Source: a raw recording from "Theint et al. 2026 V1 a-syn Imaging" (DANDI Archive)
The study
Lewy body dementias involve alpha-synuclein aggregates in cortical neurons and impaired visual perception. The authors inject primary visual cortex (V1) of Thy1-jRGECO1a mice with alpha-synuclein pre-formed fibrils, which seed aggregates, or a control solution, and image the awake mice through a cranial window over the following months.

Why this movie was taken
It is one of many recordings collected to compare spontaneous and visually evoked activity; it was not chosen for what it shows and may be uneventful. Awake, head-fixed mouse 933 faces a black screen, 5 months after injection; which injection it got is not stated. Two-photon imaging of upper-layer V1. jRGECO1a brightens in neurons and their processes when they fire; it does not report aggregates. Left: fluorescence. Right: rise above baseline (dF/F against each pixel's 30th percentile, 0 to +76%, smoothed); faint flickering grain is photon noise. Pixels 1.1 µm. Raw rate 10 Hz, 4 frames averaged, so 0.4 s per frame; 0 to 59.6 s, an excerpt of 600 of 3000 raw frames. Frames were rigidly aligned; motion in depth remains and bleaching is uncorrected. The view may be rotated or mirrored.

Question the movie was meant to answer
What spontaneous activity, if any, occurs in this field without visual stimulation, where and when?

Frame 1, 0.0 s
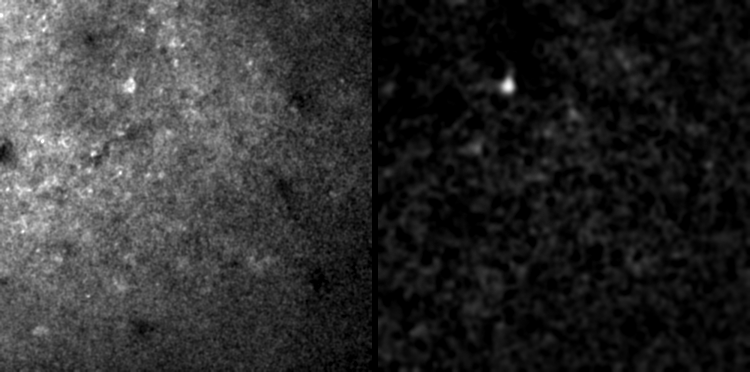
This is a small patch of upper-layer primary visual cortex, where pyramidal neurons spread their dendrites through a dense felt of axons and synapses, fed by blood vessels. When a neuron fires, voltage-gated channels admit calcium, which binds jRGECO1a and brightens it; as calcium is pumped out the signal falls quickly, with half-decays of only about 0.11 to 0.18 s after visual responses in V1 of Thy1-jRGECO1a lines [PMC6181368]. A short spike burst can therefore rise and vanish within one or two 0.4 s frames, and a signal that lasts longer usually means continued firing. V1 keeps firing in an awake mouse without patterned visual input, driven by recurrent circuits, thalamic input and arousal state. The recording probes that internally generated activity; it cannot show whether aggregates are present, and the injection is not stated.

At the start, the network is mostly quiet, with one neuron clearly active. Its compact, soma-sized body stands far above its own baseline and tapers into a short process, probably a proximal dendrite, so calcium is probably raised in both. Its rise began before the excerpt, so its onset is unknown. A few weaker patches nearby could be dim cells, neuropil or noise. The raw fluorescence is mostly diffuse neuropil with bright puncta, and the dark gaps are probably vessels or unlabelled cells. Its decline across the field may reflect uneven expression or optics, so it is not evidence of lower activity.

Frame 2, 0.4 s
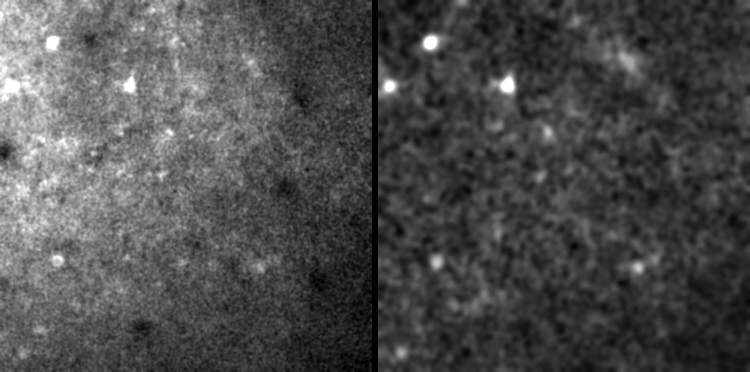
Several neurons scattered across this patch become active almost together, so the near-quiet state gives way to a burst of network activity within one 0.4 s frame. Two compact, soma-sized cells that were barely distinguishable from neuropil now match the first neuron at the display ceiling. That neuron has brightened further, with signal extending into short processes on two sides, consistent with calcium still entering its soma and proximal dendrites. At least two others farther away rise more weakly, one with a ring-like rim that suggests sensor in the cytoplasm around a dimmer nucleus.

The neuropil between them also rises, by about 18% across the whole field, as expected if many axons and dendrites are active. Dark vessel-like gaps brighten in nearly the same proportion, so much of this light probably comes from active tissue above and below the focal plane. Shared recurrent input or a brief change in arousal could recruit cells this way, but firing order is lost within the frame. The fine puncta blur or disappear in the same frame, so the focal plane has also shifted and may contribute to some of the weaker patches.

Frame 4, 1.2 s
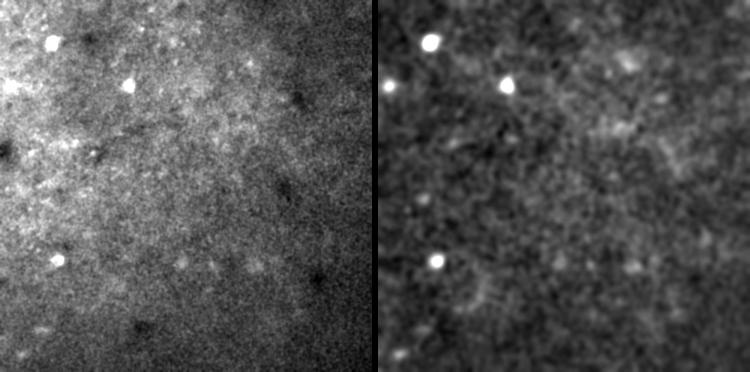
The burst is now outlasting a single brief volley, and its members follow different courses. The ring-like neuron, weak at 0.4 s, brightens in each frame until its soma looks filled and rivals the three strongest cells. jRGECO1a responds to a single spike within a few tenths of a second, so a climb over 0.8 s suggests repeated spiking, with calcium entering faster than it is pumped out. The three strongest cells stay high, probably also through continued firing, although the display ceiling hides their true peaks. A weaker, distant neuron holds through 0.8 s and then drops by about half, as expected if its firing slowed. The diffuse neuropil signal reaches its highest level so far, about 21% above rest, so the wider network is still engaged.

The first neuron's side process dims while its soma stays bright. Thin processes clear calcium faster because of their high surface-to-volume ratio, but a small depth shift could also do this, since the puncta stay blurred. The same displacement leaves the faint local neuropil patches at 1.2 s uncertain, though it would less easily explain a rise across the whole field.

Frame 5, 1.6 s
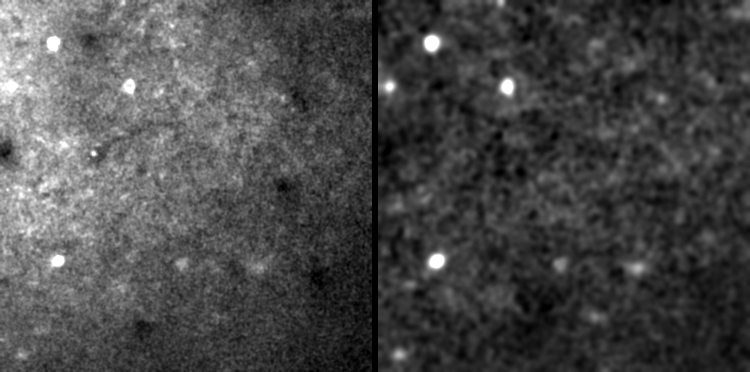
The burst begins to wane around its most active neurons. All four bright somata still stand far above baseline while the diffuse signal around them falls, from about 21% to 16% above rest. Calcium in these cells is probably being kept up by continued spiking, because this sensor would otherwise lose most of its signal within a frame; the display ceiling could hide an early decline.

The faint local neuropil patches of 1.2 s have largely gone within 0.4 s. Brief, shared activity in axons and dendrites could fade that fast. The fine puncta are still displaced from their resting pattern, so the focal plane has not returned, and I would not count those patches as a separate neuropil event.

Weaker cells have not all dropped out. The distant neuron that fell at 1.2 s rises again, a soma-sized spot stands out near it, and a dim cell near the edge of the field stays raised as it has since 0.4 s. They are probably neurons with more modest firing, though a small single-frame rise could also come from the displaced focus.

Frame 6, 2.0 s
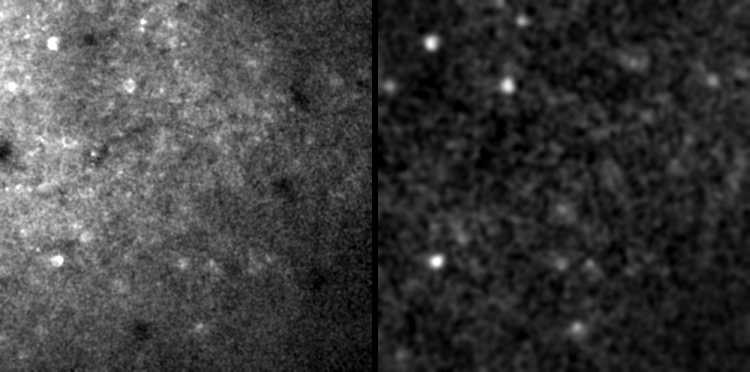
The burst is ending: all four strongly active neurons lose calcium signal together within 0.4 s. Three somata remain well above baseline but have dropped below the display ceiling, while the smallest, at the edge of the field, falls to a faint spot. Firing has probably slowed, and in the smallest cell perhaps stopped; this sensor would lose most of its signal in 0.4 s if spikes ceased, so the partial fall in the other three suggests they still fire at a lower rate. At least one soma again shows a brighter rim around a dimmer centre, as expected when less cytoplasmic signal overlies a nucleus that excludes the sensor.

The focal plane also moved back toward its resting position, as puncta and short processes in the neuropil sharpen, so some of the shared dimming may be optical. The same shift clouds a few weak spots that appear away from the group, including one soma-sized, as the brighter of the two weak spots noted at 1.6 s largely disappears. They could be newly active neurons, but need to persist to count.

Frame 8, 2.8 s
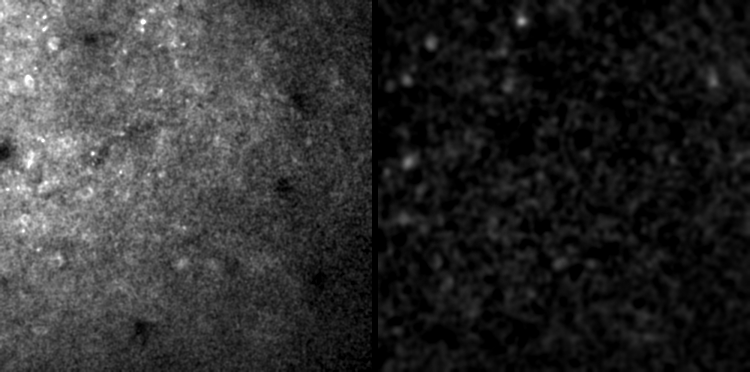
The burst is now over, and its neurons left it at different times. One of the strongest somata stays bright through 2.4 s, while another falls close to baseline and a third dims partway; by 2.8 s all are faint or near baseline. At least two of them remain recognisable in the raw fluorescence as dimmer, ring-like cells, so they did not simply leave the focal plane: firing has probably stopped and calcium is being cleared. The steepest drop, within one frame, may still be exaggerated by depth motion, as puncta blur at 2.4 s and sharpen again at 2.8 s.

As these cells decline, a small source that was weak at 2.0 s peaks at 2.4 s, and another appears among the puncta near a dark, vessel-like gap. Both outlast a frame, so brief late firing is plausible, though their size also fits processes. The soma-sized spot I flagged at 2.0 s vanished, so I would not count it as activity. Diffuse neuropil signal is lower too, consistent with a quieter network.

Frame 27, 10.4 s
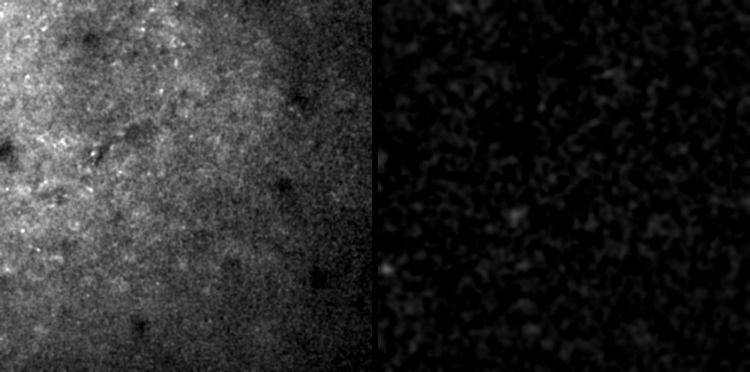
The network has settled into a mostly quiet state, broken by sparse, weak activity and no second burst of comparable size. At 4.0 s one small source, not prominent at 2.8 s, rises well above baseline and has a matching bright spot in the raw fluorescence; it is gone by 5.2 s, as expected if a neuron or dendrite fired briefly. One ring-like soma also stays modestly raised at 4.0 s, then falls to baseline. At 6.8 s a soma-sized source lights up beside the ring-like neuron of the first burst and fades over the next 0.8 s without recruiting it. A weak source toward the dimmer side of the field is visible at 2.8, 4.0 and 5.2 s and again at 8.0 s, so it is probably a real, intermittently active cell.

At 5.2 s the neuropil rises faintly, by 4 to 5%, along one side of the brighter half of the field, then returns to baseline by 6.4 s. This could be a weak shared volley of synaptic input. By 10.4 s only two faint spots remain. Several ring-like somata have also faded from the raw fluorescence while the puncta stay sharp, so these cells have probably just returned to their low resting calcium.

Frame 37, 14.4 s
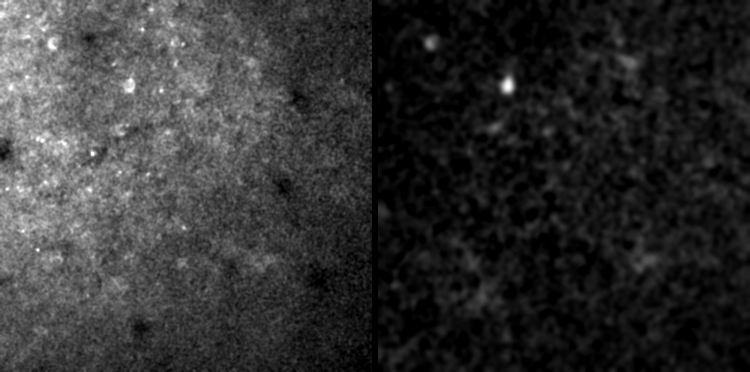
After about 2 s of near silence, neurons of the first burst become active again, one of them strongly. The neuron that opened that burst rises modestly at 13.2 s, falls back by 13.6 s, and by 14.4 s is the brightest cell in the field. There it shows as a ring in the raw fluorescence, as expected of calcium-loaded cytoplasm around a nucleus that excludes the sensor. Two separate bouts of spiking, the second larger, would explain this, and the fall within 0.4 s fits a sensor whose signal halves in under 0.2 s.

Another of the four strong cells of the first burst, also ring-like, rises with it at 14.4 s, along with weaker patches farther away, one of them at a site that was also raised in that burst. Diffuse neuropil signal rises by about 4% overall and up to 8% in the dimmer part of the field, with the puncta still in focus. The return of the same cells in a smaller volley suggests a shared input or mutual connections that recruit them repeatedly. The two faint spots left at 10.4 s are gone by 11.2 s, so they were brief or noise.

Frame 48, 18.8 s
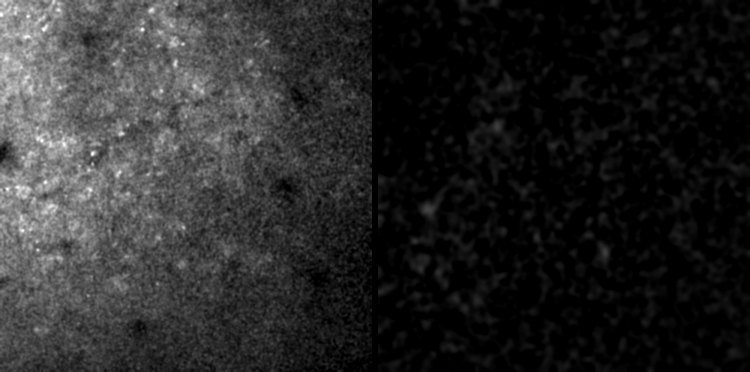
The volley at 14.4 s stays small and lasts under a second, after which the network returns to sparse firing. At 14.8 s its two ring-like neurons are weaker but still raised, while a new source appears far away in the dimmer part of the field and a soma-sized one rises beside the late ring-like neuron of the first burst, so membership shifts as the volley fades. By 15.2 s the strongest soma is only a faint spot and its ring-like neighbour is gone; both are at baseline by 16.0 s, as is the faint neuropil signal. Calcium clearance after a short bout of spikes fits this.

After a quiet interval with only weak scattered spots, one compact source, with a matching bright spot in the raw fluorescence, rises at 18.0 s and is gone by 18.8 s. It was probably a single neuron or dendrite firing briefly, without visible recruitment of neighbours. A weak source beside the vessel-like line recurs at the same place from 14.4 to 16.0 s and at 18.0 s. It may be an intermittently active process, but small movements against the dark vessel could produce the same signal.

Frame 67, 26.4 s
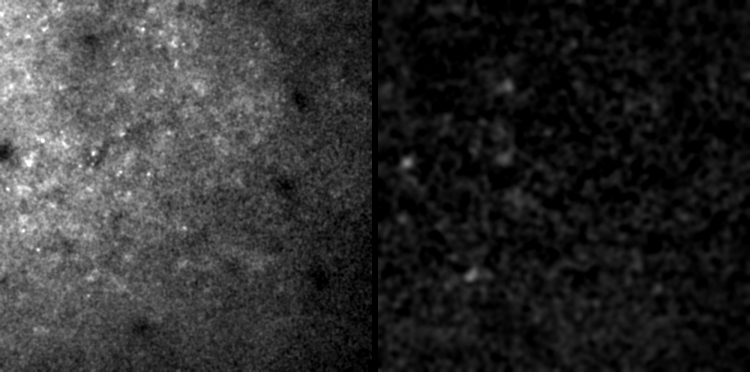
The network stays sparse at first, then several cells fire together at 23.2 s before activity breaks up again. One compact source, faint at 18.8 s, peaks at 19.2 and 20.0 s with a matching bright spot in the raw fluorescence, is barely visible at 21.2 s and is gone by 22.4 s. Two short bouts of spikes, each followed by calcium clearance, fit this course.

At 23.2 s a soma-sized cell and a small branched source rise together by nearly half above baseline, the neuron that opened the first burst rises weakly with them, and neuropil around the lower-signal margin rises by up to 8%. The two sources are dimmer at 23.6 s and gone by 24.0 s. Brief common input could recruit such scattered cells, but most of the strong cells of the first burst stay quiet, so this looks like a different, smaller grouping. At 24.4 s two soma-like cells near each other fire for a single frame.

The branched source returns alone at 25.2 s and again at 26.4 s, now with a second source beside a dark vessel-like gap, two weaker ones and a faint diffuse rise. This may be another small shared volley, far weaker than the first burst.

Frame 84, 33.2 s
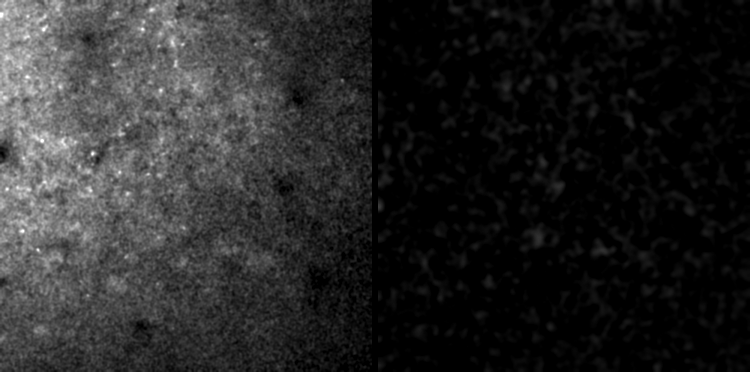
The possible volley at 26.4 s did not grow; its sources fade by 27.2 to 27.6 s, and the network returns to brief, scattered activity before falling nearly silent. At 27.6 s two adjacent sources near the dark vessel-like gap rise together, with strikingly bright matches in the raw fluorescence, and both are at baseline by 28.8 s. They may be neighbouring cells sharing input, or two branches of one neuron crossing the focal plane and carrying the same calcium signal. At 29.6 s another compact source rises, with a weaker one in the dimmer part of the field.

The strongest event of the interval follows at 30.0 to 30.4 s: one compact cell toward the dimmer side climbs over three frames to more than half above its baseline, with a sharp raw match, and is nearly gone by 30.8 s. The gradual climb suggests repeated spiking, and no neighbours join it, so one neuron can fire strongly without recruiting the network.

Neuropil rises faintly at 32.0 s over part of the brighter half, without a clearly active soma, then falls. Subthreshold recurrent or thalamic input could do this. By 33.2 s the field is among its quietest, with the puncta sharp, so the silence is probably real.

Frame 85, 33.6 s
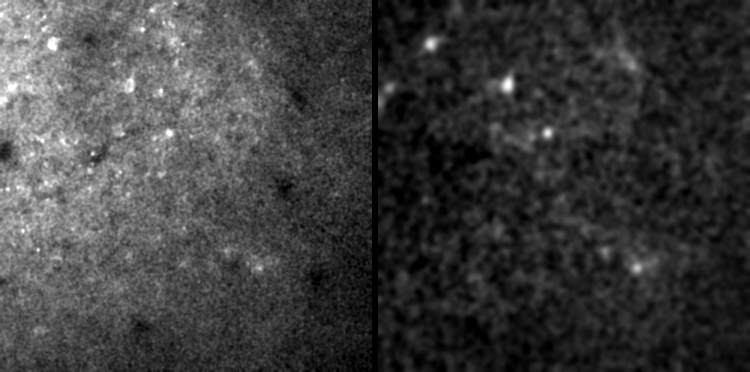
Neurons of the first burst become active together again within one 0.4 s frame, ending the near silence with a second large shared volley. The neuron that was active at the very start and another of the four strong somata rise sharply from baseline, and the small soma at the field edge and the distant cell in the dimmer half, also members of that burst, rise more weakly. A compact spot at the end of the vessel-like line, weakly raised at the start of the first burst, joins them. The first neuron again tapers to a short point, possibly the base of a dendrite. The ring-like neuron that grew slowly in the first burst is still silent. The active cells are far apart with quiet tissue between, so common recurrent or arousal-related input is more likely than local spread, though firing order within the frame is lost.

The neuropil also rises across nearly the whole field, by about 10%, as widespread synaptic activity would produce. The fine puncta keep their resting pattern in this frame, so unlike the first burst this onset is not accompanied by a visible change of focus, and the diffuse rise is probably real.

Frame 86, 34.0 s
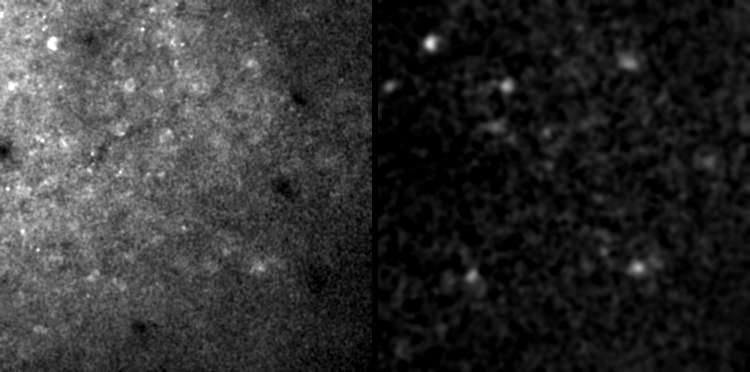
The volley continues with shifting membership rather than growing uniformly. The strongest soma near the field edge stays bright and the cell in the dimmer half holds or rises slightly, so both probably kept firing. Another source, well away from these, appears within 0.4 s with a raw-fluorescence match, at the site of the branched source active at 23.2 to 26.4 s, and a faint smear at 33.6 s gathers into a soma-sized patch; both were probably recruited slightly later.

Two of the three sharp sources dim: the compact spot by the vessel-like line falls almost to baseline, and the neuron that opened the first burst loses about a quarter of its signal and looks ring-like in the raw fluorescence. The diffuse neuropil signal falls too, from about 10% to 4% above rest. The puncta stay in focus, so these losses probably reflect a pause or slowing of firing, with this fast sensor following calcium down within a frame. Rapid changes in single cells while others hold suggest that the shared drive is uneven rather than locked to one common pulse.

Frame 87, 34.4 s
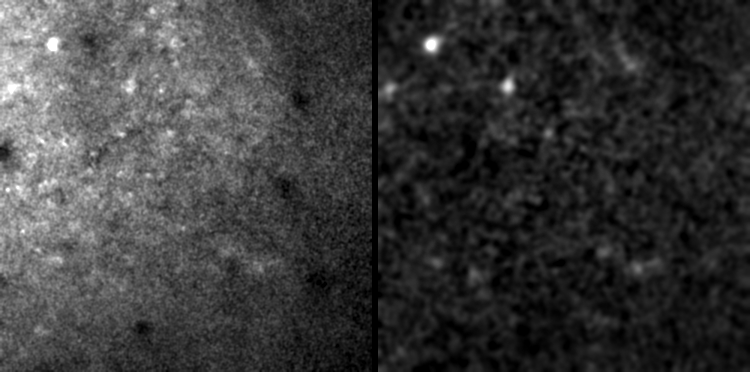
The volley surges again while its membership changes. The strongest soma, near the field edge, reaches the display ceiling, so calcium is probably still entering it faster than it is cleared, as repeated spiking would produce. The neuron that opened the first burst strengthens again and tapers to a short point, possibly a dendrite base, and the small edge soma brightens with them. The diffuse neuropil signal, which had dropped at 34.0 s, rises back to about 8% above rest, so the wider network is re-engaged and not simply winding down.

Meanwhile the cell in the dimmer half falls to a faint remnant, and the branched source that appeared at 34.0 s is almost gone. Short firing followed by calcium clearance fits losses within 0.4 s with this sensor. Many puncta blur in this frame, however, so the focal plane has moved for the first time in this volley, 0.8 s after it began. Some of the fading, and some of the gains, may therefore be optical, but the displacement came too late to have caused the volley's onset.

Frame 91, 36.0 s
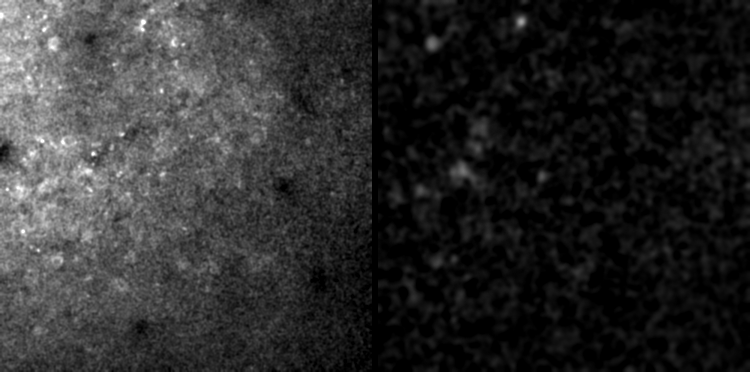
The volley peaks, recruits its last members and then ends. At 34.8 s the neuron that opened the first burst, the strongest soma and the small edge soma are all at or near their highest, and neuropil reaches about 12% above rest. The ring-like neuron, silent at 33.6 and 34.0 s and barely raised at 34.4 s, now climbs and reaches the display ceiling at 35.2 s. It also peaked late in the first burst, after the same companions, so its delay is probably a property of how it is driven, such as slower summation of inputs. A small source that appeared only at the end of the first burst follows the same order again, rising at 35.2 s, peaking at 35.6 s and still raised at 36.0 s.

From 35.2 s calcium falls: the edge soma drops out first, the first and ring-like neurons dim steeply by 35.6 s and are near baseline at 36.0 s, while the strongest keeps a faint signal, as later firing would leave. Its soma and the ring-like one remain dim and ring-like in the raw fluorescence, so clearance after firing stops is the likelier cause, not loss of focus. Puncta blur at 34.8 s, recover at 35.2 s while these cells stay bright, and are altered again at 35.6 s, so weak new patches then may be optical.

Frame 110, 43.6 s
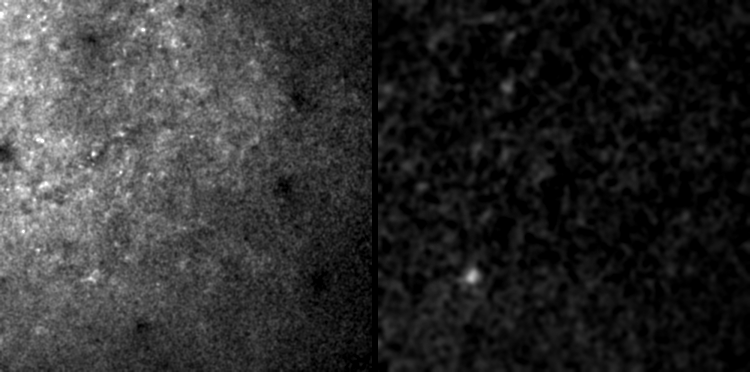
The volley is over, and the network spends this interval near silence, with sources active one or two at a time. The remnants left at 36.0 s are gone by 37.2 s, when a different small source is faintly raised with an elongated bright match in the raw fluorescence. At 37.6 s it is joined for one frame by a soma-sized source beside the late ring-like neuron. Near silence follows until a weak, scattered group appears at 40.8 s, the clearest with a bright raw match, and is gone by 41.2 s. At 42.0 s two soma-like cells rise for a frame, and the elongated source brightens again, peaking at 42.4 s, and is gone by 43.6 s. Its return suggests one neuron or dendrite firing in two bouts about 5 s apart.

At 43.6 s the small branched source that fired at 23.2 to 26.4 s and in the second volley rises strongly, with only a faint rise of the neuron that opened the first burst. It may be a dendritic branch point or a small cell body with processes. The faint neuropil rise around it could be shared input. The puncta are among their sharpest just after the volley, so the faded ring-like somata are probably inactive, not out of focus.

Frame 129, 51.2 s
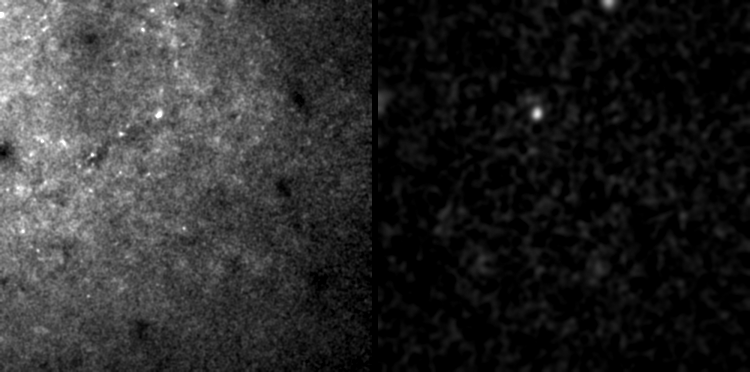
The network keeps to its sparse pattern, with one brief volley of familiar cells. The branched source that rose at 43.6 s stays moderately raised until 45.2 s and is gone by 46.0 s, which implies repeated firing over more than a second, because this sensor clears faster than that. Neuropil rises faintly in part of the brighter half at 47.2 s without a clearly active soma, so weak shared input could explain it.

At 48.4 s several members of the two large volleys fire together again: the neuron that opened the first burst, another of the strong somata, and the compact spot at the end of the vessel-like line, with neuropil up a few percent. The ring-like neuron is weak in that frame and becomes the strongest at 48.8 s, while the compact spot has already faded. It lags its companions as it did in both large volleys, here with the puncta in focus. All are at baseline by 50.0 s. Recurring membership and order point to a stable ensemble, meaning connected cells or cells sharing an input.

At 50.8 to 51.2 s a small source near the vessel-like line rises, at the site that fired at 18.0 s, with a strikingly bright raw match. A second, cut by the field edge, lacks a clear match.

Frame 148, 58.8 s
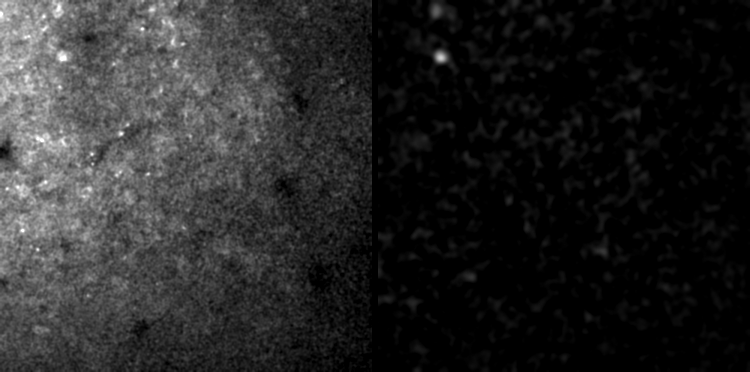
Sparse firing is interrupted once more by a small shared volley, at 54.0 to 54.4 s. The neuron that opened the first burst rises first, with the compact spot by the vessel-like line; at 54.4 s another strong soma and the small edge soma of the large volleys are raised too, and a soma that fired at 23.2 s nearly reaches the display ceiling, the brightest cell of the interval. Neuropil rises by about 4%. By 54.8 s these cells have fallen steeply, while a source beside the dark vessel-like gap lights up for a frame. The ring-like neuron, late in earlier volleys, stays silent, so membership varies.

Around this volley, single sources take turns. Both 51.2 s sources have faded by 52.4 s, when a different spot rises beside the vessel-like line. It is absent at 53.6 s, returns at 54.8 s, and fires most strongly at 56.4 s with a bright raw match, fading by 57.2 s: one cell or process active in three short bouts at roughly 2 s intervals. A soma-like source at 57.6 s, at the site of the strong lone cell of 30.4 s, peaks at 58.0 s and is gone by 58.8 s. A compact, bright source far from it appears at 58.4 s and persists at 58.8 s with a dimmer companion. Such turnover suggests independent brief spiking rather than spread.

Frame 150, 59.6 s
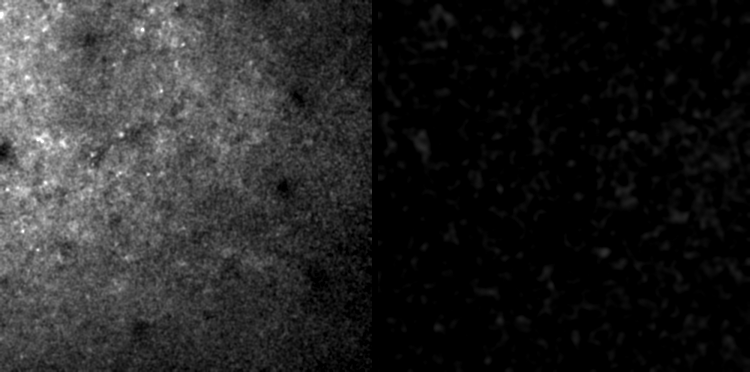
The network ends the excerpt nearly silent, after one more neuron or dendrite is briefly active. The compact source of 58.8 s is only a faint spot by 59.2 s and its companion is almost gone. Meanwhile a distant, elongated source, barely raised at 58.8 s, peaks beside a dark gap in the dimmer half, with a curved raw match that could be a dendrite or a cell edge. It is a faint remnant by 59.6 s. Short spike bouts followed by calcium clearance fit both, since this sensor loses most of its signal within a frame. The distance between them argues against local spread.

Over the minute, spontaneous activity was mostly sparse and brief, punctuated by two large shared volleys, at about 0.4 to 2.8 s and 33.6 to 36.0 s, and smaller ones at 14.4, 48.4 and 54.0 s that drew on the same few somata. Recurrent connections or a common input therefore probably bind these cells into an ensemble. Arousal was not shown, and nothing here reveals whether aggregates shape this pattern.

